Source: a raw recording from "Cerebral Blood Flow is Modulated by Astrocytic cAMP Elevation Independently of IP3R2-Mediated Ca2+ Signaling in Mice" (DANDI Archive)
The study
Astrocytes wrap the brain's blood vessels. The authors ask whether raising astrocyte cAMP changes vessel diameter, and whether this needs calcium release through IP3R2. In test mice, astrocytes express bPAC, a bacterial enzyme that makes cAMP under blue light.

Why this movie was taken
It is one of many recordings, from the comparison group for the bPAC mice. A 12-week-old female under ketamine-xylazine received a 1 s blue-light pulse (18.9 to 19.9 s). The file metadata name an Itpr2 mutant strain; the caption says only control, so IP3R2 genotype is uncertain. Somatosensory cortex is viewed from above with a one-photon macroscope. Left: albumin-mScarlet fluorescence, labelling blood plasma. Right: smoothed change from the first 18 s, -5% (black) to +5% (white). Paired bright lines along a vessel's walls mean widening, paired dark lines narrowing; one of each means movement. The clip runs 0 to 119.2 s, 150 frames, each averaging four raw frames (about 0.8 s). Sideways shifts were corrected and broad brightness changes divided out, so overall brightness cannot be judged. Light leak may dim vessels during the pulse; bleaching may slowly brighten them. Scale not recorded; it may be uneventful.

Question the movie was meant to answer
Does blue light alone, in a control mouse, affect the diameter of cortical vessels?

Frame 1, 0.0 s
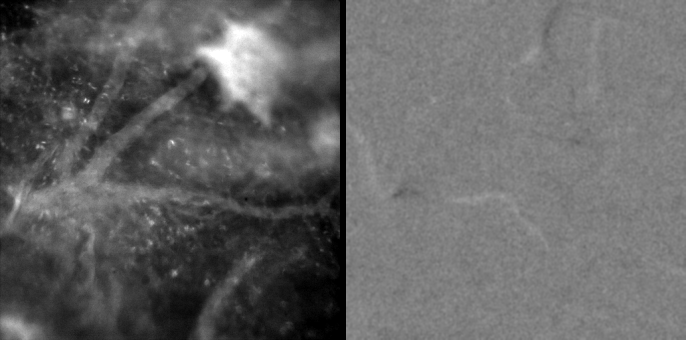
Pial and upper cortical vessels carry plasma across the brain surface, and albumin-mScarlet fills their lumens, so lumen edges report diameter. Smooth muscle sets arteriolar calibre: calcium drives contraction, while cAMP and cGMP relax it. Astrocyte endfeet, unlabelled here, wrap vessels within the cortex and can release vasoactive signals. In bPAC mice blue light would raise astrocyte cAMP. This animal is a comparison control, so the coming pulse should reveal any effect of light itself; other work has shown that blue light alone can dilate arterioles in mice without any opsin.

The system is still at baseline, nearly 19 s before the pulse. Broad, straight vessels converge on a wider trunk and appear stable, with no paired edge signal. Their shape suggests veins, but flow direction is not visible. The intense patch may be pooled or leaked tracer, and the small bright specks could be cells that took up albumin; neither can be identified here.

The bed is not perfectly still. Faint bright, winding tracks cross it, mostly without a clear partner line, plus a small dark patch and an adjacent bright-dark pair. These probably reflect spontaneous tone changes or movement in arterioles, relative to the 18 s average; they cannot be light responses.

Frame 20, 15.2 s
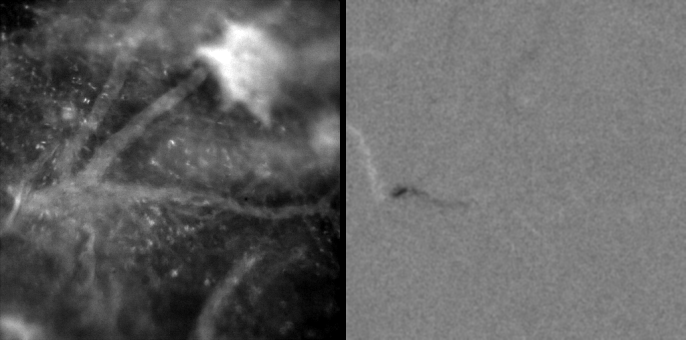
The vascular bed is still unstimulated, and its restlessness is confined to narrow vessels. Beside the trunk, one segment went from plasma-bright to dark within 2.4 s, recovered, was dark again at 10.4 s and has been bright since about 14 s. The segment continuing from its end did the opposite and is now strongly dark. At 4.0 s a hooked vessel next to the curved broad vessel brightened along its whole visible length, and within 0.8 s had lost this excess. Such flashes therefore occur without light.

These single tracks lack paired edges, so calibre change is not demonstrated. The opposite signs lie end to end rather than along facing walls, which argues against simple sideways movement. I would revise the first note's preference for arteriolar tone: shifting proportions of red cells and labelled plasma, perhaps where streams meet or divide, are at least as likely, because red cells exclude albumin. Small tone changes remain possible.

The broad vessels show no sustained widening or narrowing. Any light response must therefore outlast or exceed these reversals.

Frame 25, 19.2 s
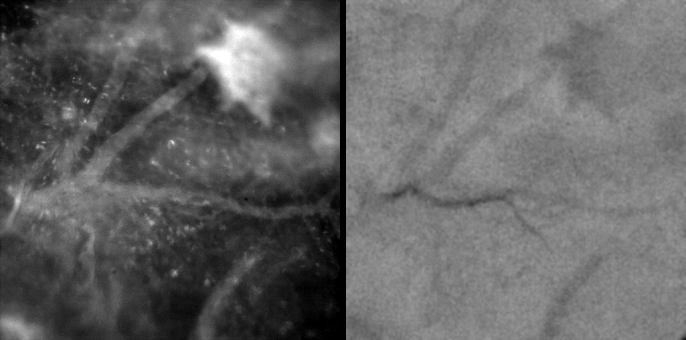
A narrow vessel running along the trunk was already changing before the light came on. Its plasma signal dropped over a growing length, with a brief retreat at 16.8 s, and by 18.4 s the loss included a side branch, while the adjoining segment stayed plasma-bright. The blue light therefore did not start this. A gradual rise in the share of red cells, displacing labelled albumin, fits the opposite signs. Narrowing of a vessel too thin for its two walls to be resolved would also give a single dark line, so tone change remains possible.

At 19.2 s the pulse is on, and the broad vessels dim across their whole width, as does the bright patch, while darker tissue brightens. Leaked light probably causes this by flattening contrast. Paired wall lines are absent, so neither narrowing nor widening is shown. The adjoining segment's lost brightness cannot be interpreted under this leak, and smooth muscle has had only about 0.3 s to respond.

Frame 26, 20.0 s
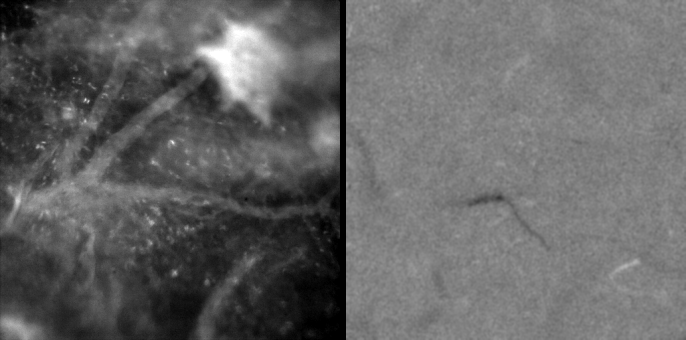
The broad vessels return close to baseline as soon as the blue light ends. Their full-width dimming, and that of the bright patch, is essentially gone within one frame, which supports leaked light rather than a change in the vessels. Their lumens have not detectably widened or narrowed. It is still early, about a second after light onset, and smooth muscle responses usually build over seconds.

The narrow vessels reverse at this moment. The vessel along the trunk regains plasma signal at its junction end, while the stretch next to the side branch, and the branch itself, remain dark; its adjoining segment, plasma-bright since about 14 s, is now dark. The plasma loss reached the junction end first and the branch last, and is clearing in the same order, as a red-cell-rich stretch carried toward the branch would. The pair has returned to the arrangement it held before 14 s, so a spontaneous reversal is likely, but its coincidence with the pulse means one trial cannot exclude a contribution from light. The hooked vessel is also partly plasma-bright, more weakly than in its flash at 4.0 s.

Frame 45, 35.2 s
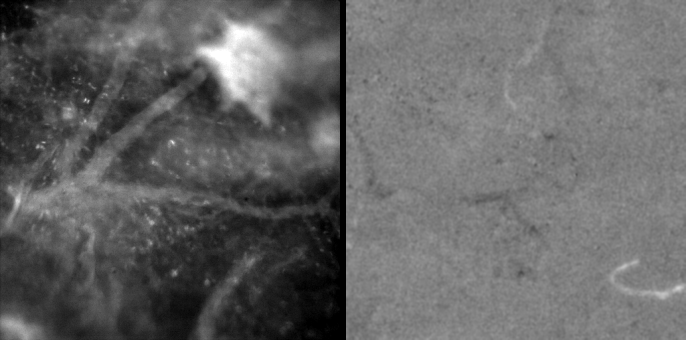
The broad cortical vessels show no sustained diameter response about 15 s after the light, long enough for smooth muscle to have acted. Their widths stay within about 1% of baseline without paired wall lines, so this control shows no detectable light effect on them so far.

The narrow vessels keep fluctuating. The one along the trunk regained plasma signal by 22.4 s, darkened again with its branch at 27.2 s, and is now less dark; its neighbour beyond the junction has stayed dark since the pulse. The hooked vessel brightened fully at 30.4 s, mostly faded by 32.8 s and is bright again. From about 32 s a winding vessel beside the bright patch gained plasma signal and has held it, while a diverging track near the patch dimmed. They are too far apart to be walls of one vessel. Their onset some 12 s after the pulse leaves a slow light effect possible, but unlike a shared dilation the vessels differ in sign and timing, which favours changing red-cell and plasma content.

Scattered dark specks slowly accumulate, probably stationary tracer bleaching while flowing plasma is renewed.

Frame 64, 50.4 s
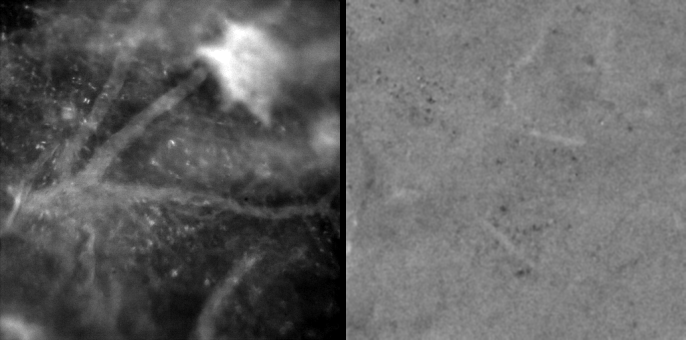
The broad cortical vessels still show no lasting diameter response some 30 s after the light. They keep nearly constant widths without paired wall lines, so the control result holds so far.

The narrow vessels continue to change independently. The hooked vessel lost its excess plasma signal within 2.4 s, regained part of it briefly at 42.4 s, and is near baseline. The vessel along the trunk and its side branch remained dark until about 43 s, then largely recovered with weaker relapses. A separate thin vessel running parallel to that branch is now weakly plasma-bright. The winding vessel beside the bright patch has kept its extra plasma signal since about 32 s, the longest-lasting gain so far. Between the trunk and the patch, a short segment carried dark and bright stretches end to end at 37.6 and 43.2 s, and is now bright throughout. Alternating stretches within one vessel fit uneven red-cell and plasma content better than a uniform calibre change, though local tone changes remain possible.

Dark specks intensify where bright, stationary specks cluster, supporting bleaching of trapped or cell-held tracer.

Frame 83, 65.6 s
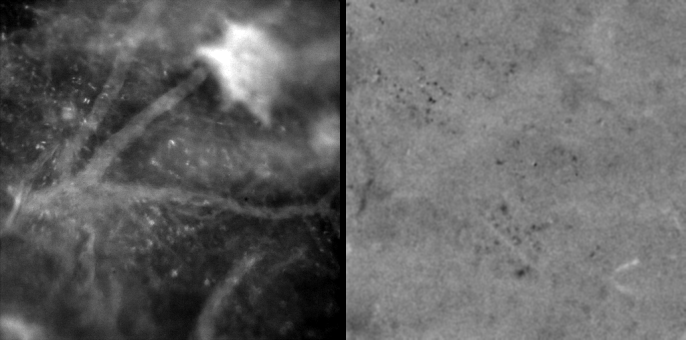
The broad cortical vessels still show no lasting diameter change about 45 s after the light, and no paired wall lines appear, so the control result holds.

The narrow vessels keep redistributing plasma signal independently. Near where the broad vessels converge, the segment that turned dark at the end of the pulse had nearly recovered by 52.8 s, deepened again to about 61 s and is now weaker. A lower fork that meets it has been losing signal steadily since the mid-40s. Plasma signal in a short stretch of the neighbouring trunk rose, disappeared and briefly returned while these tracks stayed dark, so they were not locked together as simple sideways movement would predict. The winding vessel beside the bright patch gave up its long-held plasma gain at about 58 s. Beside the curved broad vessel, the hooked vessel regained plasma signal within 2.4 s; its two bright arms converge on a bend, so they are not the walls of a widening vessel. Shifting red-cell and plasma content remains likeliest, though local tone changes are possible.

The dark specks stay in place, consistent with bleaching.

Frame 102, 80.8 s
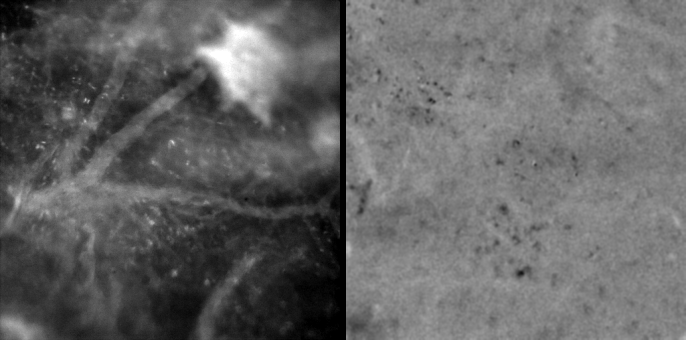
The broad cortical vessels still show no lasting diameter change about 60 s after the light, and carry no sustained paired wall lines. Where they converge, the trunk intermittently shows a weak bright band beside a diffuse darker zone, more like redistributed plasma than widening.

The narrow vessels keep fluctuating out of step. The hooked vessel peaked at 66.4 s, lost its excess plasma signal by 68.0 s, regained it at 70.4 s, and was near baseline again by 71.2 s. Such quick reversals, more than 45 s after the pulse and like one seen before it, fit changing red-cell and plasma content better than a light response, though tone changes remain possible.

The narrow track near the convergence now splits in behaviour: its upper part went from dark to plasma-bright, while the lower fork stayed dark. That fork overlies a bright, stationary streak, but it held steady until the mid-40s and then fell quickly, whereas stationary specks have dimmed at a nearly constant rate. Bleaching alone therefore explains it poorly; changing vessel content or a very local shift in position or depth remains possible.

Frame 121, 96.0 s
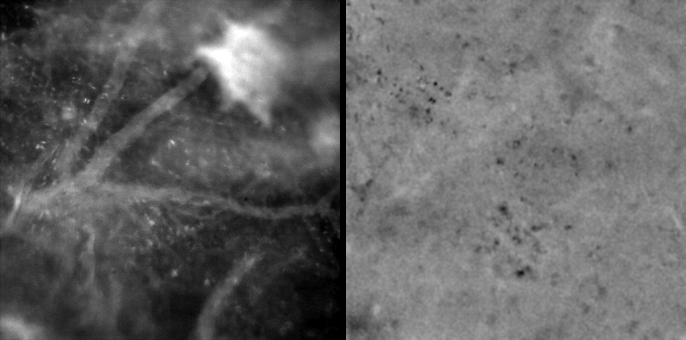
The cortical vessels still show no lasting diameter response about 76 s after the light. The oblique broad vessel has grown gradually brighter across its width since the 20s, as have the curved vessel and the far trunk, a shared trend that uncorrected bleaching of the surroundings can explain. From about 90 s it also carries a patchy plasma band along its lower side. The band reaches the convergence, where a brief bright focus at 93.6 s spreads into a weaker streak by 96.0 s. No matching line appears on the opposite wall, so a plasma-rich stream is likelier than widening.

Narrow vessels keep switching independently. The segment between the trunk and the bright patch is plasma-rich at 87 to 88 s, and the hooked vessel from 93.6 to 95.2 s. Each then returns near baseline, as in earlier reversals.

In the track near the convergence, the upper part lost its excess plasma signal by 83.2 s. The lower fork has regained about a quarter of its loss since 84 s but stays dark. Even this partial recovery is not expected of bleached, stationary tracer, so changing red-cell content or a local shift remains likelier there.

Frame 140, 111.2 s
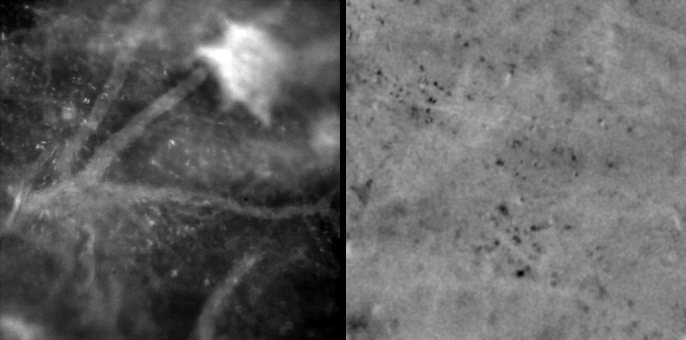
The cortical vessels still show no lasting diameter response about 91 s after the light. The oblique broad vessel continues its slow, diffuse brightening without paired wall lines, as background bleaching would give.

The main event repeats the one that ended with the pulse, this time without light. From 105.6 s the upper track beside the convergence turns plasma-bright while the trunk-side vessel joining it turns dark. The dark stretch appears at the junction end, reaches the middle by about 107.2 s and the stretch before the side branch by 108.0 s, clearing behind itself; by 108.8 s it has nearly gone. The same pairing and order as at 14 to 20 s suggest that a red-cell-rich stretch is carried along the vessel away from the junction, probably when the balance between joining streams shifts. A spreading tone change is less likely but not excluded. The earlier reversal thus needs no light to explain it.

The hooked vessel flashes again at 104.0 s and is near baseline by 104.8 s. The lower fork is still dark, as it has been since the 50s. The speck-sized losses elsewhere persist, consistent with bleaching.

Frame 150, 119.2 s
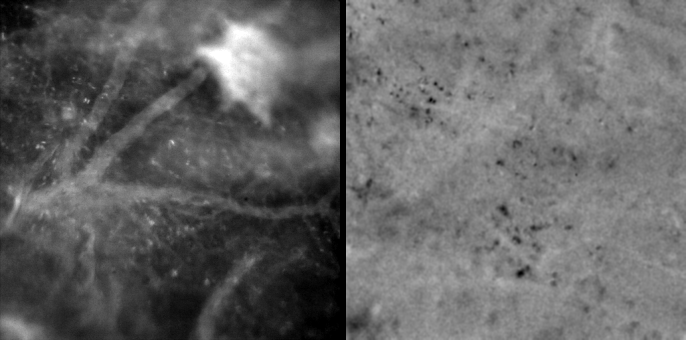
The cortical vessels reach the end of the recording, about 99 s after the light, without a convincing lasting diameter response. The oblique broad vessel is about 0.7% brighter than at the start across its lumen, without paired wall lines. This built up gradually, with similar but smaller rises in the curved vessel and far trunk, so bleaching of the surroundings explains it better than widening.

Fewer narrow vessels switch now. A thin track crossing the oblique vessel is slightly more plasma-rich at 113.6 s, and a short segment near the far end of the trunk, which had brightened slowly for about a minute, weakens from about 116 s. The forked stretch near the convergence stays dark, so its cause remains unsettled. The stationary speck losses persist, as bleaching predicts.

In this control, then, blue light caused no visible calibre change in the broad vessels. That is a limited negative: they are probably veins, and in opsin-free mice light dilated surface arterioles but left veins unchanged (PMC5290324). Changes in unresolved vessels could be missed.

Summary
Cortical surface vessels carry labelled albumin in plasma, while red cells exclude it. Smooth muscle sets arteriolar calibre, and unlabelled astrocyte endfeet can influence it inside the cortex. The broad vessels here, probably veins, held nearly steady throughout. Narrow vessels were restless from the first frame: the hooked vessel flashed plasma-bright at 4.0 s, before any light, and again repeatedly from 20 to 104 s. From about 14 s the vessel along the trunk darkened while the segment joining its end brightened; this reversed as the pulse ended, and the same paired pattern returned at 105.6 to 108 s without light. During the pulse (19.2 s) the broad vessels dimmed across their full width, then recovered by 20.0 s, as leaked light would predict. A winding vessel beside the bright patch stayed plasma-bright from about 32 to 57 s. Changing red-cell and plasma content is the likeliest cause, though tone changes were not excluded. Stationary specks dimmed steadily, probably through bleaching, and the broad vessels brightened slightly and gradually, most clearly the oblique one.

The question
Partly. In this control, blue light alone caused no detectable diameter change in the broad vessels: in the 15 s after the pulse their measured widths stayed within about 1% of baseline, and no paired wall lines appeared. Later drifts of up to about 4% in apparent width built up slowly in the two oblique vessels, as their surroundings bleached, and are not a convincing response. The 19.2 s dimming crosses whole lumens and vanishes with the light, so it is not narrowing. The narrow-vessel reversal at 20.0 s coincided with the pulse but began before it and recurred without it, so it is weak evidence of a light response; the change at 32 s began about 12 s after light and cannot be assigned from one trial. The negative is limited: no arteriole is identified, narrow vessels' walls are unresolved, anaesthesia may alter reactivity, and this is one pulse in one animal. In opsin-free mice, light above about 0.5 mJ dilated arterioles but not veins (PMC5290324), so steady veins cannot show that arterioles ignore light. The movie does not test bPAC, cAMP or IP3R2.

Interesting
The dark stretch in the vessel along the trunk appears first at the junction, then reaches the side branch one to a few seconds later, in both episodes. This could be a red-cell-rich stretch carried along when the balance of joining streams shifts; simulations show that red cells can divide very unevenly at bifurcations (PMC4552763). I am moderately confident that this beats sideways movement, but less sure that it excludes spreading tone. Fast two-photon line scans with labelled red cells and resolved walls would separate these.

Stationary specks lose signal in place at a nearly constant rate. They may be perivascular macrophages or other cells holding albumin. I am fairly confident about bleaching, but unsure of cell identity. Varying the excitation dose would test bleaching; CD206 staining would test identity. The fork near the convergence differs: it was steady until the mid-40s, fell until about 84 s, then partly recovered, so bleaching alone does not explain it.

The intense patch keeps its general shape for two minutes, with only a slow, slight brightening in part of it. It could be leaked or pooled albumin, suggesting local barrier damage, but confidence is low. Depth imaging, a second freshly injected tracer and later histology could distinguish leakage from a blood-filled vessel.

